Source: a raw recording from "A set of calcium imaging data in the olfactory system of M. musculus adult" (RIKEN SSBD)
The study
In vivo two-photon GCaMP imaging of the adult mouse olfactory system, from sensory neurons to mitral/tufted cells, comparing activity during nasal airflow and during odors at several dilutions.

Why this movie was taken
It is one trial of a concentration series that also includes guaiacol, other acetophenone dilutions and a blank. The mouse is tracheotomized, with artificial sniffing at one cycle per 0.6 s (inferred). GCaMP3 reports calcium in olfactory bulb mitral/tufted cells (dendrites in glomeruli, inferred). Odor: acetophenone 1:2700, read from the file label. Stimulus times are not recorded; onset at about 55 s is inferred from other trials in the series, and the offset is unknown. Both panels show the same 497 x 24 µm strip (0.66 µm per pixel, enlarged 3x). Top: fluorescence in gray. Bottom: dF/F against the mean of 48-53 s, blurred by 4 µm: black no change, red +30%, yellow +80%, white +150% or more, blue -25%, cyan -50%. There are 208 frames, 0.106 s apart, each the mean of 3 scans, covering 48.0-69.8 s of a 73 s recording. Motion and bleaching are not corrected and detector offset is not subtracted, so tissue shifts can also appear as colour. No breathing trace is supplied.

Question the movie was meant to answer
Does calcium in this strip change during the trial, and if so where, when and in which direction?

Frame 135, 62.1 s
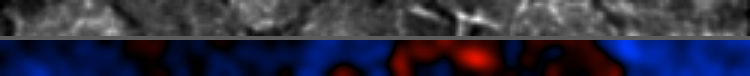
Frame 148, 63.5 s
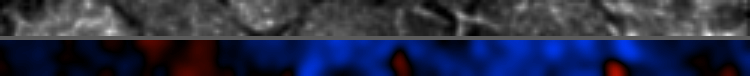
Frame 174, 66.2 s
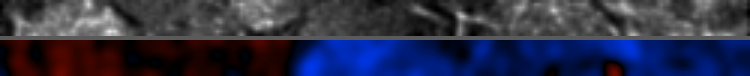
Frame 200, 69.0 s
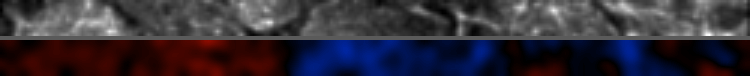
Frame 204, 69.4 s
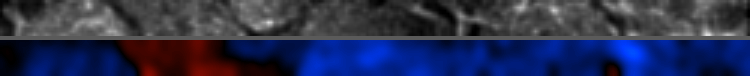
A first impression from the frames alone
Excited glomerulus sinks gradually into a long, sharply bounded undershoot that outlasts the odor response. Frames: GCaMP3 in the core is about 6% below baseline at 62.1 s, about 12% at 63.5 s and 11-19% at 66.2 s, and is still about 14% down at 69.8 s. The low deepens over 2-4 s, so it is not just the fast end of the response. It stops at a glomerular edge, and tufts beyond the border regain rhythm sooner. From the notes, the no-odor trial lacks it. The notes consider adaptation and inhibition. An untested alternative is haemodynamic: functional hyperaemia confined to an active glomerulus is known in olfactory bulb, and extra blood could absorb fluorescence with this slow build-up. Against that, the core also loses most of its sniff rhythm, which absorption alone should scale only slightly. Inference: reduced drive or inhibition is more likely, with an unknown vascular share.

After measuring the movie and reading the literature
Odor-excited glomerulus falls quiet for seconds afterwards
In one mouse, after an odor had strongly excited one relay station of the olfactory bulb, that station's calcium signal sank below its starting level for about eight seconds, to the end of the movie, and its response to each puff of nasal air shrank to about a third, while two nearby stations that the odor had suppressed recovered at once.

What is not tested comes first. There is no calcium-insensitive channel, no recording of sensory terminals, no drug, and only one mouse with one trial per condition. The cause below is therefore inferred.

Mitral and tufted dendrites in this strip carry a calcium rhythm at the artificial sniff rate before any odor. Acetophenone 1:2700 raises the central glomerulus by 43% and doubles its rhythm. When the response ends, near 61.5 s, the signal overshoots downwards: 9% below baseline by about 62 s, 17% near 65 s, still 14% when the movie ends. The blank does not. The observation is real, with one overstatement: the low is sharply edged only towards the small round glomerulus, and grades into a 9-12% low across strand and tufts on the other side. The tufts do recover sooner. After-lows in excited tissue are clear in 3 of 4 odor movies, marginal in the fourth and absent in the blank.

The rhythm says most about the cause. In the core it falls to about a third, whereas simple dimming would leave 83%, or 66% if half of the light were detector offset. Over all excited regions, rhythm is below proportional in 16 of 16 region-trials, and clearly so under the harsher assumption in 11 of 16. The low also follows excitation, not place: two left glomeruli suppressed by acetophenone rebound with full rhythm (4 of 4 region-trials), yet both dip by 16% and lose more than half of their rhythm after guaiacol 1:900 excites them.

A stricter test asks for lost rhythm at normal brightness. After acetophenone 1:100, 12 of 26 tiles show it: all 10 on the strand side, but only 2 of 16 in the core, which keeps about three quarters. So the dissociation is local. Other results go against a single account: the strand can be dim with nearly proportional rhythm, guaiacol 1:2700 is proportional too, and the right-hand region stays low after the high dose without having been excited. Indicator nonlinearity and a minor optical share remain possible.

The best-supported reading is a temporary loss of the excited glomerulus's airflow-driven excitation; adaptation and inhibition cannot be told apart. The slow sinking may be lingering excitation hiding suppression already in place, which is inference.

The likely source paper could not be opened and may plot these traces. The nearest opened paper, PMC13066794, already reports that odor-excited mouse glomeruli are suppressed afterwards, giving a persistent inverted pattern. Reduced input is a documented cause of such suppression (PMC8059884) and of habituation (PMC4585128). What is left is the loss of sniff-locked rhythm, partly separable from brightness: a new case of a known kind.

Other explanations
(a) Haemodynamic or scattering darkening as main cause, about 7%; a minor share is not excluded, and the strand would fit it. Against: rhythm lost at normal brightness in the strand-side tiles, 11 of 16 region-trials well beyond proportional, no scaling with excitation. PMC5066842 reports glomerular intrinsic reflectance signals of about 2-9 per mille, but that is reflectance, not two-photon attenuation. Vessel width was not measured.
(b) Movement, focus or bleaching, about 3%. Against: checks.
(c) Valve or flow change at stimulus end, about 6%. For: in the blank the left glomeruli fall 12-15% from about 55.5 to 61.5 s, so switching alone alters the signal. Against: no after-low in the blank, and the left glomeruli recover fully in the acetophenone trials.
(d) Calcium extrusion or indicator behaviour alone, about 9%. For: GCaMP nonlinearity would reduce rhythm at low calcium. Against: it does not explain near-absent rhythm at baseline brightness in the strand-side tiles.
(e) Within the neuronal family, adaptation of input versus inhibition: not separable here. PMC8059884 and PMC4585128 lean to reduced input; PMC13066794 says simple sensory adaptation is not enough.

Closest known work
NEAREST, opened: PMC13066794 (mouse bulb and locust, 2026), two-photon GCaMP6f imaging of mitral/tufted dendrites per glomerulus. OFF responses are anticorrelated with ON responses and persist for seconds up to a minute, attributed partly to suppression of ON-responding glomeruli. Same: excited glomeruli are suppressed for seconds after odor, and this part is therefore known. Differs: awake mice, population vectors, fixed concentration; no sniff-locked amplitude in the passages read. Left as new: only the loss of the airflow-locked rhythm and its partial separation from mean brightness.
PMC8059884 (opened): suppressed mitral/tufted calcium often accompanies reduced glutamate input; mainly scored during odor.
PMC4585128 (opened): 30 s of odor reduces later odor responses for minutes through reduced peripheral input; tested with later pulses, not as an undershoot.
PMC13116878 (opened): resting glomerular calcium depends partly on airflow-driven sensory firing; no odor-offset result in the passages read.
PMC5066842 (opened): intrinsic glomerular signals are small and mostly scattering; bears on the vascular rival.
Patterson et al. 2013 (odor afterimage): seen only as a reference, not opened.

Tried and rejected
Depth scaling with excitation: not found (rho -0.11, n 14). Depth scaling with baseline sniff amplitude: not found (rho -0.20). Dose scaling in the core could not be tested, because at 1:100 it is still excited for most of the post-odor time. A general claim that rhythm and mean dissociate was narrowed after tiling: only 12 of 26 tiles. Fitted rhythm phase differs between early and late windows, but a small error in the assumed sniff frequency would do that, so phase was not interpreted. Gray-panel ratios rejected for amplitude. Movement rejected. Not measured: vessel width; no calcium-insensitive channel. Literature searches on hyperaemia gave only the intrinsic-signal paper as directly useful. The statistics cut off in a check were redone in a check.

